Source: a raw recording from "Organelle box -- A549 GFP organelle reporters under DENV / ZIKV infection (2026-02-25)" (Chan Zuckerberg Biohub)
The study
Live A549 human lung adenocarcinoma cells, each well carrying one GFP-tagged organelle marker (EDC4, MAP1LC3B, NCLN, ATP1B3 or GOLGA2), were imaged in 3D every 6 h on a spinning-disk confocal in two uninfected wells, one Dengue-virus well and one Zika-virus well per marker. Filming began a few hours after virus was added to the infected wells; no dose is given.

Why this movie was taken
It is one of 18 uninfected control fields for the EDC4 marker (wells A1, B1), here from well B1, for comparison with 9 Dengue and 9 Zika fields. Left: GFP-tagged EDC4, a marker for P-bodies, as a maximum projection that may not span the whole cell depth, gamma 0.7, fixed contrast; the brightest parts can saturate. Right: label-free phase of the same field, one plane, reconstructed from brightfield. 0.352 µm per pixel. Only 4 frames, at 0, 6, 12 and 18 h after the first; cells can move, divide or detach unseen between them. No correction for bleaching, drift or focus was added. There is no nuclear or infection channel. The field was not chosen for what it shows and may be uneventful.

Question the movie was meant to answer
Without virus, how do the EDC4-GFP signal, its distribution within cells, and the cells' number and shape compare across 18 h?

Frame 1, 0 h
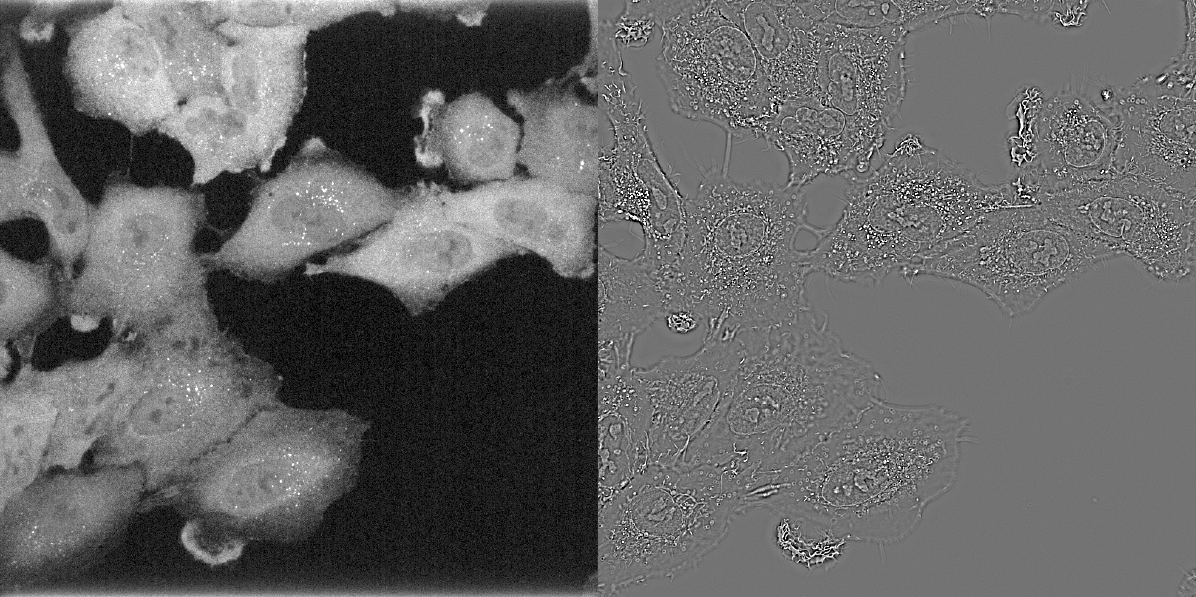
These A549 cells carry GFP on EDC4, the scaffold that helps the activator DCP1 and the enzyme DCP2 work together to remove mRNA caps. EDC4 is known to move between a soluble cytoplasmic pool and P-bodies, membraneless condensates of decapping factors and translationally repressed mRNA. P-body number and size therefore shift with mRNA supply, translation and stress. Flaviviruses have been reported to disperse or co-opt P-body proteins, so these uninfected cells show how much the system varies without virus.

At the start the cells, about 19 by their nuclei, are well spread and in interphase by appearance, forming loose islands with open substrate over nearly half the field. Both pools of EDC4 are present: a haze fills each cytoplasm, while discrete puncta, presumably P-bodies, often gather near the nucleus. Nuclei are somewhat dimmer and contain darker patches matching the nucleoli in phase, as expected for a mainly cytoplasmic protein. Neighbours differ: the angular cell in the close-up holds many bright puncta (roughly 37), while the one to its left, with similar haze, has about 12 fainter ones. Haze brightness also varies, through expression or cell thickness. Thin processes bridge some gaps, and free edges carry ruffles. A few compact, rough-textured bodies beside the spread cells are probably rounded or dying cells, or retracting margins; one frame cannot distinguish these.

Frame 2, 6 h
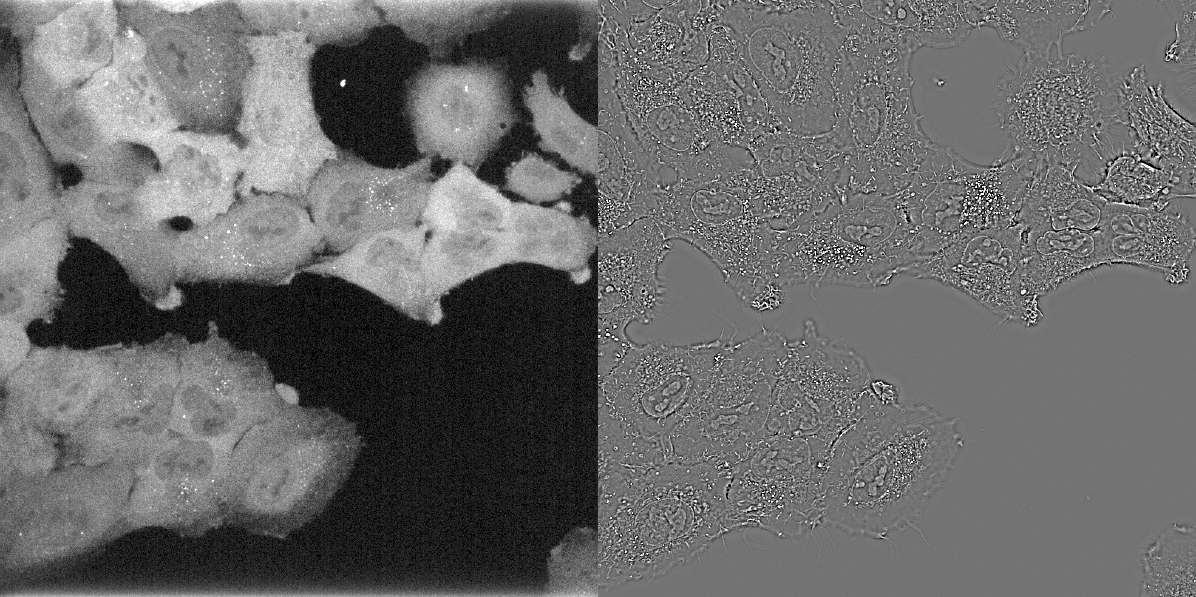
The cells are rearranging into tighter sheets, as motile epithelial-like cells do when they crawl and re-form contacts. The upper cells have closed most of their gaps, while the cell body that bridged to the lower island is gone from that place, leaving open substrate between the groups. Visible nuclei rise from about 19 to about 26. Some now lie in close, compact pairs where fewer, larger nuclei lay before, in the upper sheet and in the lower island, as sister cells would after an unseen division; migration from outside could also add cells.

EDC4 stays partitioned between soluble haze and P-bodies, with cell-to-cell differences intact, but puncta per unit of cell area fall by more than half. Sharing among more cells explains part of this, yet the brightest puncta also drop in total, from 67 to 46. The broad cell at the lower island's right edge, probably the same one, goes from about 27 clear puncta to 3 while its haze hardly changes. That disfavours simple bleaching; condensates may have dissolved as mRNA supply or translation changed, though the sampled depth could contribute.

The rough crescent beside that cell has vanished, and similar bright tips now cap margins elsewhere, which favours transient ruffling or retracting edges for some of these bodies. Near the upper gap, a cell has a granular outline fringed with fine peripheral fibres. It still shows a dim, nucleus-shaped area and a few very bright EDC4 puncta, so it is probably a partly rounded interphase cell: P-bodies disassemble for mitosis in other human cells (PMC3534667).

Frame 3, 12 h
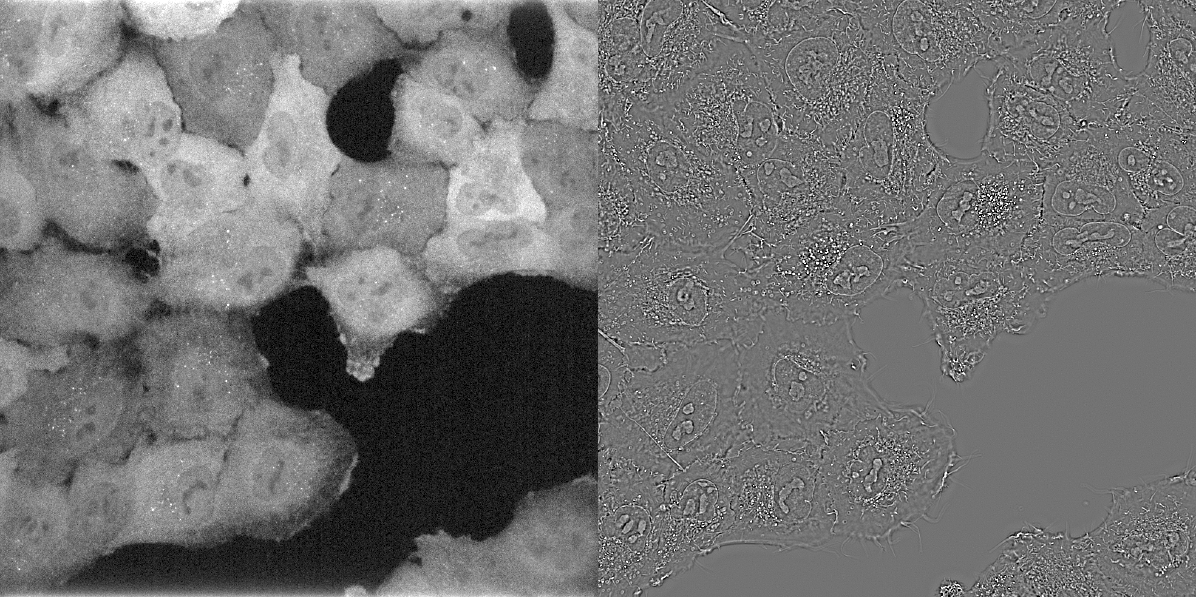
The cells have crawled and spread until the upper sheet and lower island meet along their left side, reversing the separation seen at 6 h. Cells now cover about three quarters of the field, up from about 60%. The upper gap has narrowed too, and fine strands span the small holes left where margins have yet to seal. A further group has advanced into the lower right, where only one cell's margin showed at 6 h, so migration from outside clearly adds to the population. One cell points a ruffled, tapering tip into the remaining space; a single frame cannot say whether it is advancing or retracting.

Where the granular, partly rounded cell lay by the upper gap, two flat cells now sit side by side. They differ in haze, and the dimmer one alone carries a few very bright puncta like those of the granular cell. It is therefore probably that cell re-spread beside a migrating neighbour, rather than one of two sisters, although a division cannot be excluded.

EDC4 remains split between haze and P-bodies. Two neighbouring cells of the upper sheet keep dense granules beside the nucleus, with EDC4 puncta in the same region; both hold fewer puncta than at 6 h (about 21 to 13, and 11 to 7). Uninfected cells may therefore lose some P-bodies as mRNA supply or translation shifts. Cytoplasmic haze is almost unchanged, so bleaching is a weaker explanation than a change in sampled depth or cell flattening.

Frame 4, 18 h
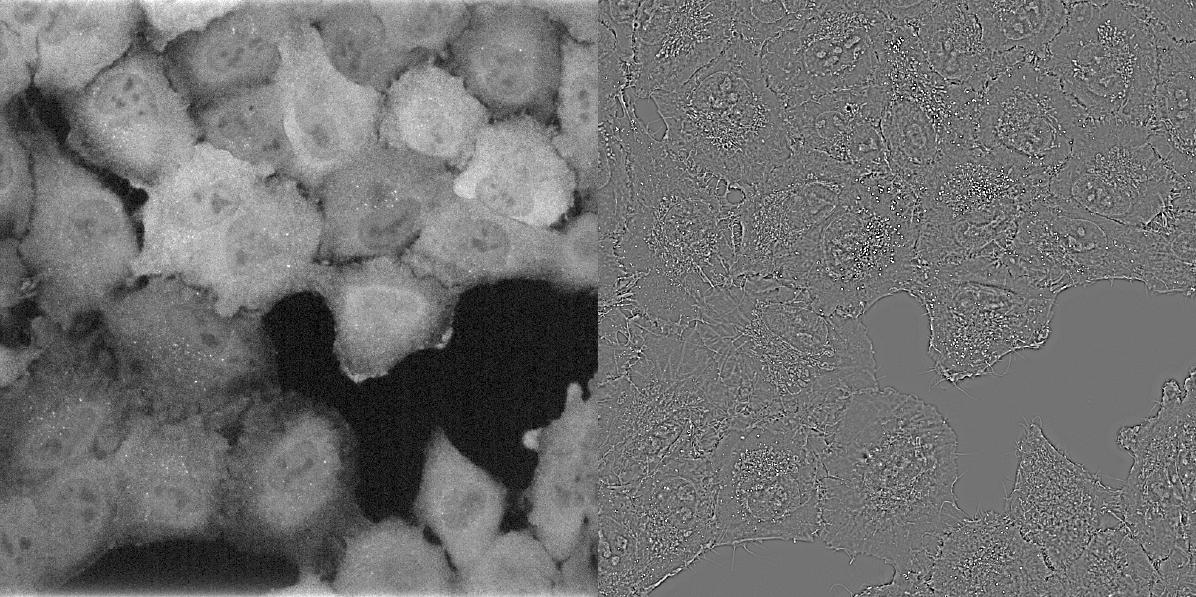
The cells are closing the sheet: both holes in the upper group have sealed as neighbours spread or moved into them. A narrow dark cleft now runs along its left. Phase shows textured cytoplasm across most of it and smooth bare substrate in only a couple of small windows, so it is mainly very thin lamella with incompletely sealed junctions. The cell with the tapering tip has kept its tip in place while its body and nucleus shifted toward it and its front broadened into a ruffled margin, which favours protrusion over the retraction left open at 12 h. The group that had entered at the lower right has grown to several cells, one pointed, and reaches further into the remaining space; continued migration probably explains most of this, though unseen division could contribute.

EDC4 remains mostly soluble, with a few bright P-bodies. The island's edge cell still holds only a handful of puncta, much as at 12 h, but across the field the brightest puncta fall again, from 29 to 13. This time the haze dims too, by about a tenth. Fine fibres, probably basal actin bundles, now show in phase in the lower cells while their nuclei blur, so a lower focal plane may hide puncta. P-body loss in this interval therefore remains unproven, but uninfected cells clearly vary in visible puncta, a baseline for judging any viral effect.

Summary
EDC4 is a decapping scaffold that exchanges between soluble cytoplasm and P-bodies, so its puncta report how much of it is condensed. At 0 h, spread A549 cells in loose islands carried both pools: a cytoplasmic haze and many puncta, often near the nucleus. Neighbours differed strongly. By 6 h the upper cells had drawn into a tighter sheet, leaving open substrate above the lower island. By 12 h the two groups had met along the left and more cells had entered at the lower right; the holes in the upper sheet had sealed by 18 h. One cell's ruffled tip (12 h) broadened into a margin by 18 h as its body followed, which favours protrusion. The population grew denser through migration and probably division: close nuclear pairs at 6 h suggest sisters, but no division was caught. EDC4 stayed mainly cytoplasmic, with nucleoli dark. Visible puncta became fewer from the first interval onward, with the steepest fall in density by 6 h, though true P-body loss was not established.

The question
This movie answers it partly. Cell number and packing are the clearest part: visible nuclei rise from about 19 to 26 by 6 h and about 30 by 12–18 h, and cell cover from about 53% to 80% of the field, as angular, spread cells become a more polygonal sheet. EDC4 shows haze and puncta in all four frames. Median haze stays nearly level to 12 h and is about 10% lower at 18 h. Clear puncta fall from roughly 120 to 50, 30 and 20 per 10,000 µm² of cell area, and the brightest from 67 to 46, 29 and 13 in the whole field, so spreading alone does not dilute them. Three other uninfected fields, covering both wells, decline likewise, apart from one exceptional cell that keeps many bright puncta through 18 h. The early loss with steady haze fits bleaching poorly. The last step is less certain, since basal fibres in phase suggest a lower focal plane in the lower cells; thinner cells and the partial projection could also contribute. Six-hour gaps prevent reliable lineage tracing, and neighbouring fields of one well are not independent replicates.

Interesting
1. P-body abundance does not simply follow EDC4 level: at 0 and 6 h some dim cells hold clear puncta while some brighter cells show few. At 6 h one dim upper cell has about 20, while a cell over 1.5 times brighter beside it has about 3. mRNA supply or another component, such as DDX6 or LSM14A, may limit condensation. Moderate confidence, because haze also tracks thickness and bright haze can hide faint puncta. Test by segmenting whole-depth stacks, with DDX6 staining.

2. Puncta decline as the sheet fills, with much of the loss in the first 6 h and in both uninfected wells. Recovery from handling, crowding or ageing medium could alter translation or mRNA turnover. Proliferation may add to it: in other human cells P-bodies disassemble for mitosis and daughters start with fewer than the mother had (PMC3534667). Energy shortage alone fits poorly, since blocking ATP production increases P-bodies in other cultured cells (PMC11217408). Low confidence. Test by varying density and refreshing medium, with a cell-cycle reporter, and fixed endogenous EDC4 to exclude bleaching.

3. Two neighbouring cells in the upper sheet, probably the same pair, keep dense granule clusters beside their nuclei in phase at 6, 12 and 18 h. EDC4 puncta lie in the same perinuclear region but are far fewer and do not match the granules one for one, so most granules are probably lipid droplets or lysosomes. The angular cell of 0 h had similar granules and puncta in the same neighbourhood and could be their parent, but this is a guess. Moderate confidence that most granules are not P-bodies, low for identity. Test with BODIPY and LysoTracker.

